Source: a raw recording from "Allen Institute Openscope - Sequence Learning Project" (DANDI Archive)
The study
Head-fixed mice on a running wheel passively watch three 2 s natural movie clips (A, B, C; greyscale footage of mice and their surroundings). Two-photon imaging before, during and after training with a fixed A-B-C order asks whether cortical neurons come to predict a learned sequence, and whether this is common to several visual areas.

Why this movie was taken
It is one of many recordings, not chosen for what it shows. It is an excerpt from a training session with no earlier A-B-C training on record, repeats 456-466 of 500, about 46 min in. Awake female mouse, 102 days old, Cux2-CreERT2;Camk2a-tTA;Ai93(TITL-GCaMP6f); lateromedial visual cortex (LM), 269 µm deep. GCaMP6f in upper-layer excitatory neurons brightens when a cell fires. Left: fluorescence, fixed contrast. Right: dF/F against each pixel's median in this clip, 0% black to +43% white. Clips follow back to back every 2 s (C at 0.8 s, A at 2.8 s, B at 4.8 s, and so on). Mean running speed per 3 s is 36-67 cm/s throughout. 142 frames over 59.26 s, each averaging 4 raw frames (about 0.4 s), so fast events are blurred; 1.2 µm pixels. Motion-corrected by the authors, cropped, shrunk and smoothed; flickering speckle is noise.

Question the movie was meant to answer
Which cells, if any, change in brightness, when, and is there any relation to the clips or to running?

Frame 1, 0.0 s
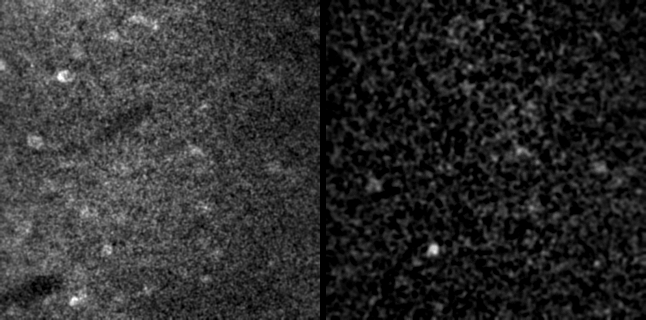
The tissue is lateromedial visual cortex, a higher visual area that receives strong input from primary visual cortex. At this depth the labelled cells are excitatory neurons, probably of deep layer 2/3 or near layer 4. When one spikes, calcium enters through voltage-gated channels and binds GCaMP6f, which brightens within tens to hundreds of milliseconds and fades over several hundred more, so each 0.4 s frame reports recent firing rather than single spikes. In other work, such neurons respond sparsely to particular natural-movie features, and running can change their gain. Here A, B and C repeat in fixed order, so a cell driven by one moment of a clip should return about every 6 s. The mouse runs fast throughout, leaving little contrast with rest.

Clip B is in its last second, and the population is mostly quiet. One soma beside the lower vessel region stands well above its own median, and three or so others are only faintly raised, close to the noise. Several resting somata show as rings because the indicator is largely kept out of the nucleus; the brightest of these are not raised in dF/F, so their brightness reflects baseline calcium or expression rather than a new response. Dark elongated gaps are probably blood vessels. One frame cannot tie the active cell to clip B.

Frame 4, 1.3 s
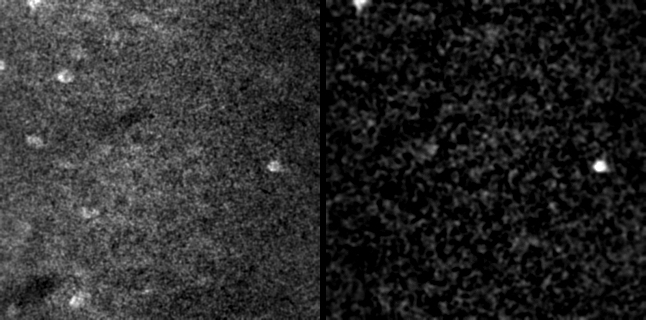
Firing passes between a few neurons as clip B gives way to C. The soma beside the lower vessel fades through 0.4 s and is gone by 0.8 s, about the pace expected as calcium is cleared and GCaMP6f releases it. A neuron on the far side of the field, only faintly raised at first, turns strongly bright by 0.4 s and stays so to 1.3 s. Its earlier faint rise was probably the start of this response, and the sustained signal suggests a burst or repeated spiking. Because it began before C started at 0.8 s, C's onset did not trigger it; late B content, spontaneous firing or anticipation remain possible.

A soma at the upper edge brightens about half a second into C, a candidate response that needs repeats.

At 0.4 s, a soma near the left margin, a central patch and a faint left-field process also brightened, then dropped within one frame. Resting somata kept their brightness and the tissue shifted sideways by less than half a micrometre, so brief near-synchronous firing explains this better than brain motion, although the shared horizontal band leaves a short axial shift possible.

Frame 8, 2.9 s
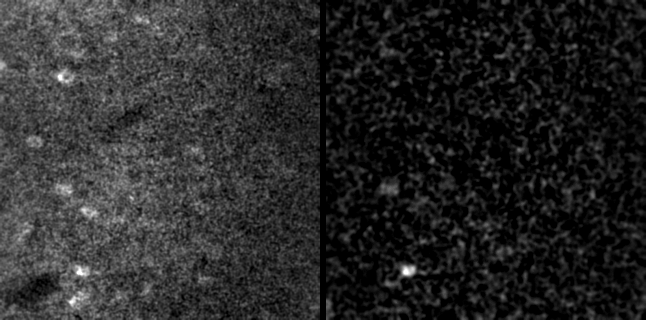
The two neurons active early in clip C stop firing, and after a near-silent moment two others become active around the change to A. The far-side soma and the one at the upper edge are both much dimmer by 1.7 s and back near their medians by 2.1 s. This decay is what calcium clearance and GCaMP6f unbinding would give after a burst, so their firing probably ended around 1.3 s, well before C did.

A left-field soma below the upper vessel rises weakly, clearly by 2.5 s, and is still raised at 2.9 s. It started before A began at 2.8 s, so late C content or spontaneous firing fits better than A's onset.

A neuron beside the lower vessel jumps from baseline to strongly bright within one frame at 2.9 s. That fits a short-latency response to A, but 0.4 s averaging cannot exclude firing just before it. It lies about 40 µm from the soma that fired in late B, so it is a different cell and A's onset stays open as its drive.

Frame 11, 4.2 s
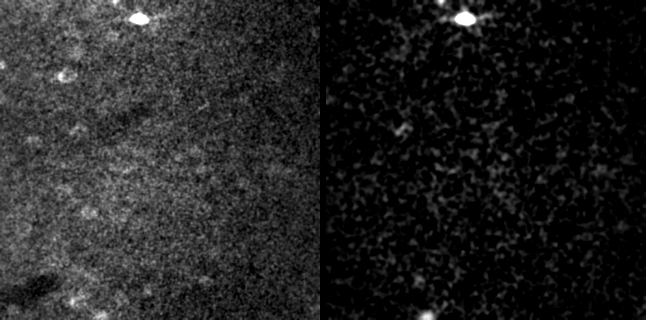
A neuron at the upper edge fires strongly about 1.4 s into clip A. It goes from near its median at 3.8 s to beyond the dF/F ceiling at 4.2 s, with short extensions that are probably calcium-filled proximal dendrites. So large a jump in one frame suggests a burst. Two somata at opposite edges of the field brighten in the same frame, so mid-A content could be driving several cells, but one pass cannot show this. The next test is about 10.2 s.

The neuron beside the lower vessel dims steadily from 2.9 s and is almost at baseline by 4.2 s, fitting a brief burst near A's onset followed by calcium clearance.

The weakly raised left-field soma drops at 3.4 s, returns at 3.8 s and is lost at 4.2 s. Resting somata elsewhere hold their brightness through these frames, so intermittent weak firing fits better than axial brain motion, though so small a signal cannot exclude it. A ring beside the upper vessel begins to brighten at 4.2 s, perhaps the start of another late-A response; a mid-field soma faint only at 3.4 s stays ambiguous.

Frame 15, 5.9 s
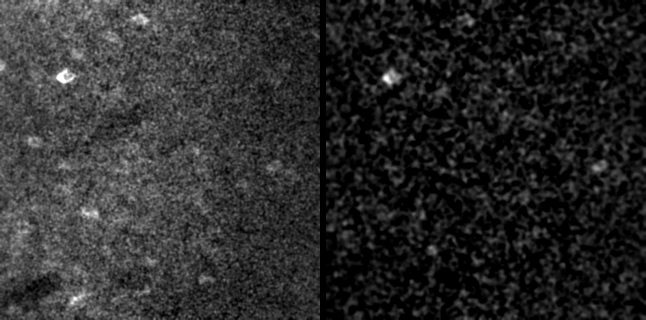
A neuron that sat at rest as one of the brightest rings fires in clip B. It stays near its median at 5.0 s, passes the dF/F ceiling at 5.5 s, about 0.7 s after B began, and has dimmed by 5.9 s. Its ring shape persists, so its high resting fluorescence did not prevent a large calcium response. Background also rises at 5.5 s, but over the vessels as much as the tissue, so it is probably stray screen light rather than neuropil firing. B content may drive the cell; the test is about 11.5 s.

The upper-edge neuron stays saturated at 4.6 s, then decays into B to roughly a third of its peak by 5.9 s, fitting a burst that ended around A's close.

The ring beside the upper vessel strengthens at 4.6 s, late in A, and vanishes by 5.0 s. Other resting rings do not change with it, so it probably fired briefly.

One cycle after the start, the lower soma that fired in late B is only faintly raised 1.1 s into B, so any B drive there varies in strength. The far-side soma is faintly raised too, at the phase where its first response began.

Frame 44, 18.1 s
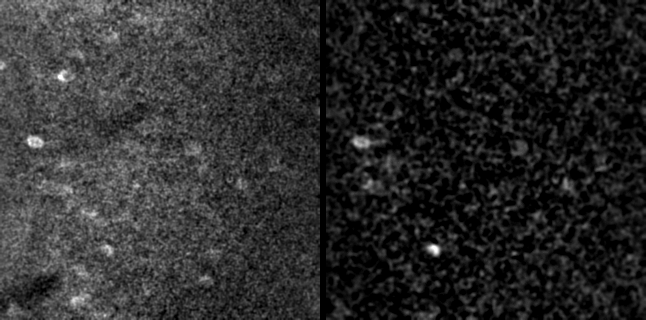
Two separated phases of the sequence now recruit the same neurons again. Late in B, the far-side neuron and a left-field neuron with a short dendrite-like process fire together at 6.3-7.1 s. The far-side cell fires again at 12.2-13.0 s, with the left-field cell weak, and is nearly gone by 13.4 s. A neuron in the lower part of the field, active in late B at the start, is strong at 12.2 and 18.1 s, 1.4 and 1.3 s into B, and faint at 5.9 s. A recurring late-B feature may drive all three.

In A, a mid-left neuron saturates at 8.8 s, near A's onset, and again at 10.5-11.3 s. The neuron beside the upper vessel fires late in A at 10.5 and 16.4 s, as at 4.6 s, though it was also bright early in C at 7.6 s. A lower-edge neuron also fires late in A, strongly at 16.4 s.

Other cells fail the test. The upper-edge neuron is silent at 16.8 s, where mid-A drive predicted high signal, and a neuron beside the lower vessel fires early in C at 13.0 s but did not in the first cycle. Running stays fast, and its 3 s averages are too coarse to explain or exclude these brief, cell-specific changes.

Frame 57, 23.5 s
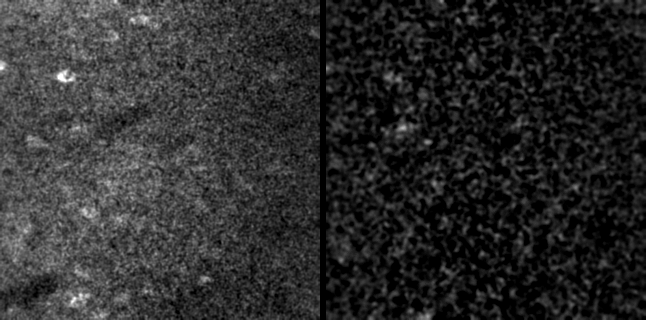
A late-B group fires once more, one cell after another. The lower neuron peaks first at 18.1 s and is quiet by 18.9 s. The far-side neuron and the left-field neuron with a process peak at 18.5 s, before C starts at 18.8 s, and are near baseline by 19.3-19.8 s, as in earlier cycles. Late-B content probably drives them, though learned anticipation cannot be separated from this.

A soma near the left margin saturates with them at 18.5 s. It brightened at this phase at 0.4 and 12.2 s too, but it is raised again at 20.2 s in C and 21.4 s in A, so tuning to one clip is doubtful.

The left-field soma below the upper vessel fires at the end of C, peaking at 20.6 s before A begins, as it did weakly at 2.5 s. A mid-left neuron then saturates at 21.0 s, 0.2 s into A, and is nearly at baseline by 21.9 s; it also fired at A's onset at 8.8 s, and it is a different cell from the one at 2.9 s. Late in A, at 22.3 s, the lower-edge neuron, the upper-edge neuron and, more weakly, the neuron beside the upper vessel fire together.

At 23.5 s, 0.7 s into B, no bright resting ring shows the strong response seen at 5.5 s, arguing against a reliable B drive there.

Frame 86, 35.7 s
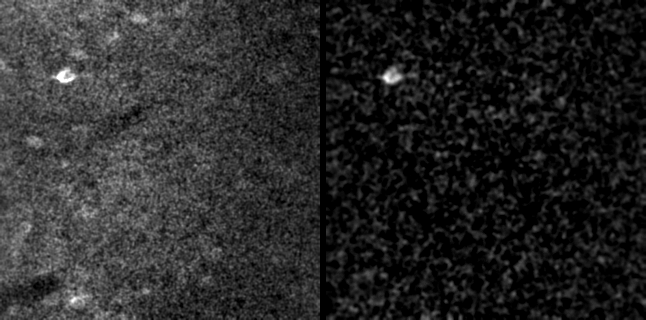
The neurons that favour late B and late A have each now repeated. The far-side neuron and the left-field neuron with a process fire together around 24.4 and 30.3-30.7 s, with the lower neuron and a neighbour of the far-side cell active at the same phase, and they fade after C starts. All were bright before C's nominal start, favouring late-B drive or anticipation over C's onset.

The neuron beside the upper vessel fires late in A at 28.6 and 34.5 s, as on every earlier pass. It also fires early in C at 31.5-31.9 s, so its preference for late A is strong but not exclusive. The lower-edge neuron joins it at 28.2 s. The mid-left neuron saturates at A's onset at 26.9 s and again late in A; the neuron beside the lower vessel that fired at A's onset at 2.9 s does so again at 26.9 s, after skipping the passes between.

A neuron with one of the brightest resting rings fires 0.9 s into clip B at 35.7 s. It is the cell that fired 0.7 s into B at 5.5 s, was only weakly raised at 23.5-24.0 s and not clearly at 29.8 s, and brightened moderately late in C at 26.5 s. B may still drive it, but only on some passes and not alone.

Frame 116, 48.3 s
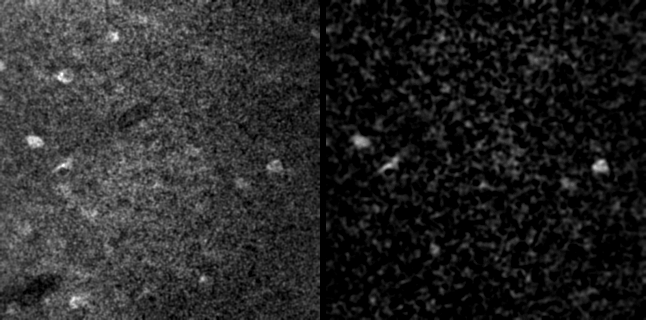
The late-B neurons behave as a loose group whose members fail and recover together. In B ending at 36.9 s, the far-side neuron, the left-field neuron with a process and the lower neuron show no clear response, and only the far-side cell's neighbour is faintly raised. At 42.4 s the far-side and left-field neurons are strong again, 1.5 s into B, and at 48.3 s they respond weakly, 1.4 s into B. The neighbour is strong the first time and faint the second, and the lower neuron is weak on both. A shared late-B feature, common input or a shared change in state could produce this; anticipation of C remains possible.

The neuron beside the upper vessel fires late in A at 40.3 s and only faintly around 46.7-47.1 s. A neuron beside the lower vessel is strong at 37.0 and 43.3 s, around the start of C as at 13.0 s, but its first rise at 36.6 s precedes C. An upper-edge neuron, weakly active from late B into C, saturates 0.6 s into A at 45.4 s and fades during B. The brightest resting ring, still bright at 36.1 s, stays near its median 0.7 s into the next two B clips.

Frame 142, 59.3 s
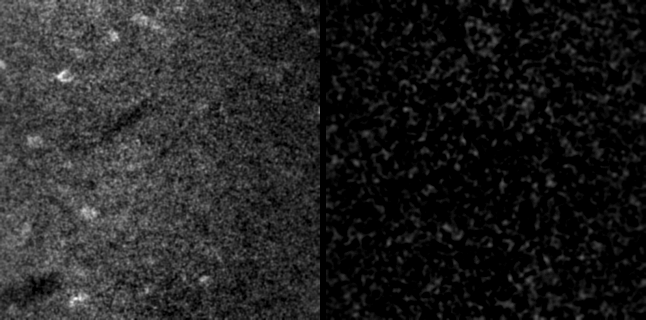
The late-B group falls silent on this pass. The far-side, left-field and lower neurons all stay near their medians at 54.2 and 54.6 s, 1.3 and 1.7 s into B. Nothing suggests that motion hides them, since resting somata keep their brightness. The neuron beside the upper vessel also fails late in A at 52.5 and 58.4 s. Running slows over these passes, from 65 cm/s at 48-51 s to 36-45 cm/s afterwards, so a change in arousal or motor state could contribute, but so could chance.

The upper-edge neuron saturates 0.4 s into A at 51.3 s, its second strong A response in a row, and the left-field soma below the upper vessel is active late in C at 50.4 s and in A at 51.7 s.

A different lower-field neuron, about 50 µm from the late-B one, is briefly raised at 52.5 s, saturates at 54.6 s with a probable proximal dendrite, decays through C and rises again to a second peak at 57.2 s. Firing across A, B and C shows no clip preference. A soma beside the lower vessel is bright from 55.9 s, before A starts, so A's onset did not trigger it.

The mid-left neuron fires late in A at 58.4-58.8 s. By 59.3 s, 0.5 s into B, the population is quiet.

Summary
These upper-layer LM neurons carry the movie sparsely: only a few fire strongly at any moment. Spiking admits calcium, GCaMP6f brightens, and the signal usually fades within one to two seconds. Quiet does not mean silent, because in mice of this genotype population-style imaging detected only about 16% of single spikes and 24% of spike pairs [PMC8060029].

Two phases recur. Late in B, four separate neurons fire: the far-side cell, its neighbour, the left-field cell with a process and the lower cell, which often peaks one frame (0.4 s) before the far-side one. Late in A, the neuron beside the upper vessel and the lower-edge neuron fire. Other cells fire irregularly. The neuron bright in the lower field at 53.8-57.6 s is not the late-B lower cell; it lies about 50 µm away.

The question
Largely answered for the clips. The far-side cell responds on eight of ten B-to-C changes, beginning 1.1-1.7 s into B, before C starts, and nowhere else. The left-field and lower neurons respond, sometimes weakly, on the same eight passes and miss the same two, near 36 and 54 s. The upper-vessel neuron fires late in A on the first eight passes, though also in C at 7.6 and 31.5 s; the lower-edge neuron does so on the first seven. Clip content is the simplest drive, but the order never changes, so anticipation cannot be separated.

Running is unresolved rather than irrelevant. Both missed late-B passes fall in the slowest of the ten late-B bins (44 and 42 cm/s; the rest 54-67), and the mouse ran faster in the bins holding late B and early C (mean 59 against 50 cm/s). With ten passes and 3 s averages this is only a hint. Across mouse higher visual areas even the sign of the link between speed and activity varies [PMC8967903]. Background brightness also steps with the clips, equally over vessels and tissue, which is probably stray screen light rather than firing.

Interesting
First, late-B neurons fail together at 36 and 54 s, which points to shared drive or a shared change in state more than to independent inputs. The far-side response also shrinks over the minute, so adaptation, arousal, gaze or chance could contribute. All 500 repeats with pupil, eye position and fine-grained speed would test this.

Second, anticipation could be tested with shuffled order. In a random-order recording of apparently the same field eleven days later, a cell at the far-side position gave no clear late-B response in ten B clips and brightened in two C clips. That mouse was stationary and the depth match is uncertain, so this decides nothing, but matched cells across days could.

Third, the neuron with the brightest resting ring responds strongly but rarely, at 5.5 and 35.7-36.1 s in B and moderately at 26.5 s in C. High expression, raised resting calcium or frequent low-rate firing could explain its baseline. Targeted electrical recording, or a static red marker, would help.

